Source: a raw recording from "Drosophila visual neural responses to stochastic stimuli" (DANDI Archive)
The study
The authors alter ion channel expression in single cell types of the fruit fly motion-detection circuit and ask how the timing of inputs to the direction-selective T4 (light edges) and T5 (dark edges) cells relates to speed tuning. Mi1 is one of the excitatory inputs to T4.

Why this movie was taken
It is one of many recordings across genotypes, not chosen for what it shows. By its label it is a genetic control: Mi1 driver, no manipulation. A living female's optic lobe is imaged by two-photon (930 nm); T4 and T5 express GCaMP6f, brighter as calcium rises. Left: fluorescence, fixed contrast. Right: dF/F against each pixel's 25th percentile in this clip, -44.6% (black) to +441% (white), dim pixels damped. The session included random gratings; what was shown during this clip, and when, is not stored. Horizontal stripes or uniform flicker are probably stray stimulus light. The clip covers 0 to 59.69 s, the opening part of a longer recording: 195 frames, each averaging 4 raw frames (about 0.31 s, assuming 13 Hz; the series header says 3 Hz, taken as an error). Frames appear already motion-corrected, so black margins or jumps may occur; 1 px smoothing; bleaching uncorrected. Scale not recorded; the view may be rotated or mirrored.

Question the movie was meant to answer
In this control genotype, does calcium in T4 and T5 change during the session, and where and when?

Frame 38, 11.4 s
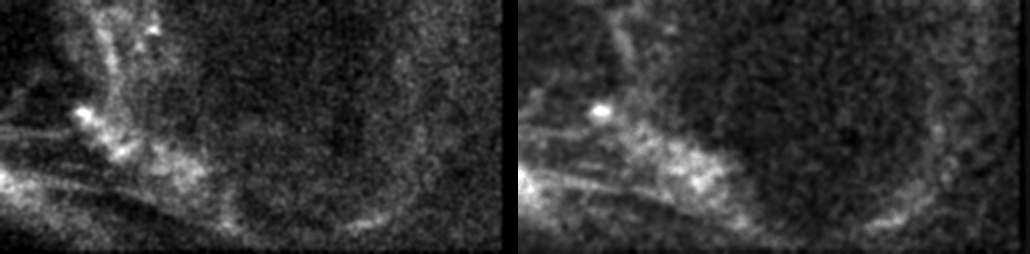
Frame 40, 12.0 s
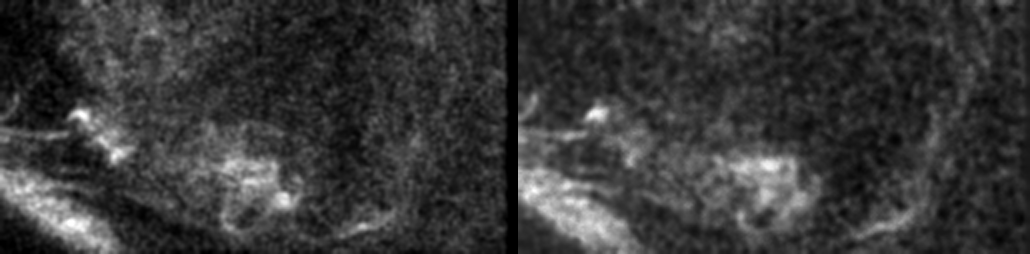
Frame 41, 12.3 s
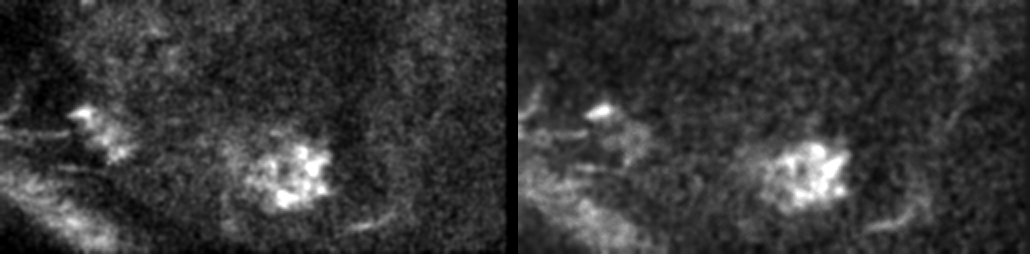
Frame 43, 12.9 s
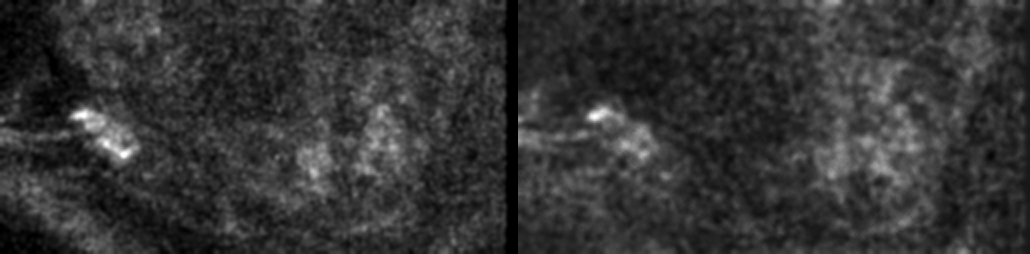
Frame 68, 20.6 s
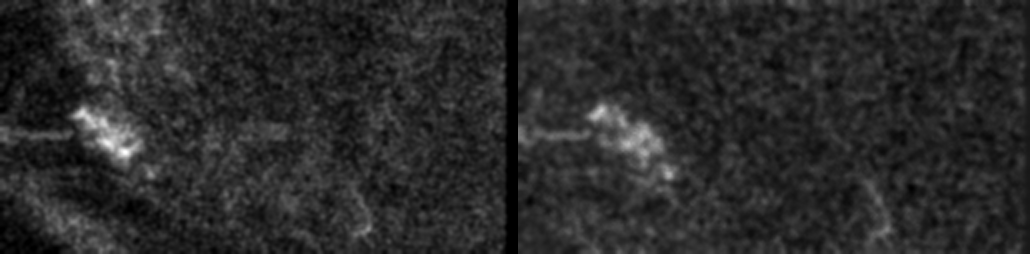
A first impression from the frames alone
One neuropil follows only brightening while its neighbour follows both polarities. Seen: the separate neuropil is strong at 11.4-12.6 s and 35.4-38 s, with its order along the band reversed the second time, but stays quiet during the dimming waves near 24 and 47 s, which drive the broad neuropil strongly. Known: T4 dendrites are in medulla layer 10 and receive light-edge input, while T4 and T5 axons share the lobula plate. Inference: the band may be T4 dendrites, so a single plane could separate T4 input-side calcium from mixed output. It responds to both travel directions, as would be expected where dendrites of all four T4 subtypes intermingle, whereas output layers should separate direction.

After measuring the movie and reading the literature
Separate band responds only to light edges
In one fly's optic lobe, a separate band of tissue, most likely the input branches of the light-edge cells (T4), lit up in both of two brightening sweeps and in neither of two darkening sweeps, while the neighbouring area responded to all four.

T4 cells collect their inputs on dendrites in the innermost medulla and send axons to the lobula plate, where they lie beside the axons of T5 cells. T4 answers light edges and T5 dark edges. A plane catching both places should show one zone that follows only brightening and another that follows both.

First, the limits. No counterstain, T4-only or T5-only driver, or stimulus log is available, so the name of the tissue is inferred. The clip holds only two brightening and two dimming sweeps.

Stray light in the darkest pixels reports the screen. It climbs near 9-15 s and 33-38 s and falls near 22-26 s and 46-50 s, with the same timing in four other flies. The order in which tissue lights up shows one direction for the first pair of sweeps and the opposite for the second.

The band beyond the dark gap rose in 2 of 2 brightening sweeps, by 435 and 221 raw units, and in 0 of 2 dimming sweeps (-5 and +4). The broad neuropil rose in 4 of 4, by 112 to 189 units. Changing or omitting the stray-light subtraction made no difference, and a planted dimming response of 10% of the first brightening response would have been detected; 5% might not. Neuropil tiles sharing the band's timing mostly responded to the first dimming edge, so a missed visual field is unlikely.

The band lit in one order in the first sweep and the reverse in the second, over two to three frames. It responded to both directions, but with one brightening sweep each, its direction preference is not settled (index 0.18; neuropil zones 0.44 and -0.28). The two dimming sweeps lit different neuropil strips, as expected of direction layers.

Repetition is weaker than I first reported. A comparable corner band is clean in one of five other movies, of the same genotype. One more is partial, two are not specific because much of the image favours brightening, and one moved too much.

Also against a simple account, the band rises early near 8 and 32 s, dips, and decays slowly.

I support the first reader's reading, T4 dendrites beside the lobula plate, at about 85%. A T4 fibre bundle is the main rival. It is not new: T4 dendrites imaged in the medulla from a shared driver are already known to prefer light edges, and sorting T4 from T5 by edge polarity is routine. The source paper could not be opened. What remains is practical: this public recording probably holds dendrites and terminals in one plane.

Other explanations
1. Stray stimulus light: rejected, under 3%. Its step is about 45 units lasting about 10 s; the band peaks far above it, ordered in space, and falls while the light stays on.

2. The dimming edge missed the band's visual field: about 4%. Neuropil tiles with matched ON timing responded to OFF1, and both OFF sweeps agree. Timing is only an indirect match.

3. A T4 fibre bundle, axons or cell bodies rather than dendrites: about 8%. It would give the same polarity. The gap fibres also rise with ON2. Width and texture favour dendrites but do not decide.

4. T5 dendrites in the lobula: under 2%; the polarity is opposite.

5. Processing: under 2%. Subtraction was varied without effect. Saturation touches at most 1.8% of band pixels, above 1% only in frame 39, and would shrink ON, not hide OFF. Averaging four raw frames (0.31 s) and smoothing would dilute, not erase, an OFF response, and the neuropil's OFF response survives the same processing. Bleaching fails because the band responds again at 35 s. The excerpt is a limit: two sweeps per polarity, from 780 of 12762 raw frames.

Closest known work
Nearest: PMC10673857 (opened at the passage): imaged T4 dendrites in the medulla and T5 dendrites in the lobula from a shared driver, because the cells are unambiguous there; T4 ROIs preferred ON edges. Same: compartment, driver logic, polarity. Differs: jRGECO1a, expanding discs to find ROIs, and the passage read has no comparison with the lobula plate in the same plane. What is left as new: only that such a comparison is present in these public recordings.
PMC7069908 (opened): review; T4 responds to ON edges with little or no OFF, T5 the reverse; four direction layers in the lobula plate.
PMC5582866 (opened): T4 dendrites lie in the most proximal medulla layer; recordings are from the lobula plate.
PMC6797552 (opened): T4 path from lobula plate to M10.
PMC8371135 (opened): T5 dendrites imaged in the lobula with Tm9.
PMC8769539 (opened) and PMC13211874 (opened): separate T4 and T5 terminals by ON/OFF edge responses.
PMC10522332 (opened): calls ROIs T4- or T5-dominant by light versus dark edges.

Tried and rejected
Stray light as source. Missed visual field (weakened). Background subtraction hiding an OFF response (five readings agree). Saturation. Weak OFF response hidden by averaging over the band (tiles; injection limit about 10%). Direction order as frame noise (opposite slopes).
Withdrawn: repeat in 3 of 5 movies, because held-out and whole-image comparisons leave 1 clean. Withdrawn as evidence: the band tile null in a check, inflated by band activity.
First decoding script failed, rerun; the darkest-pixel trace in other2 is unusable and the second column of the a check plot was miscomputed and not used.

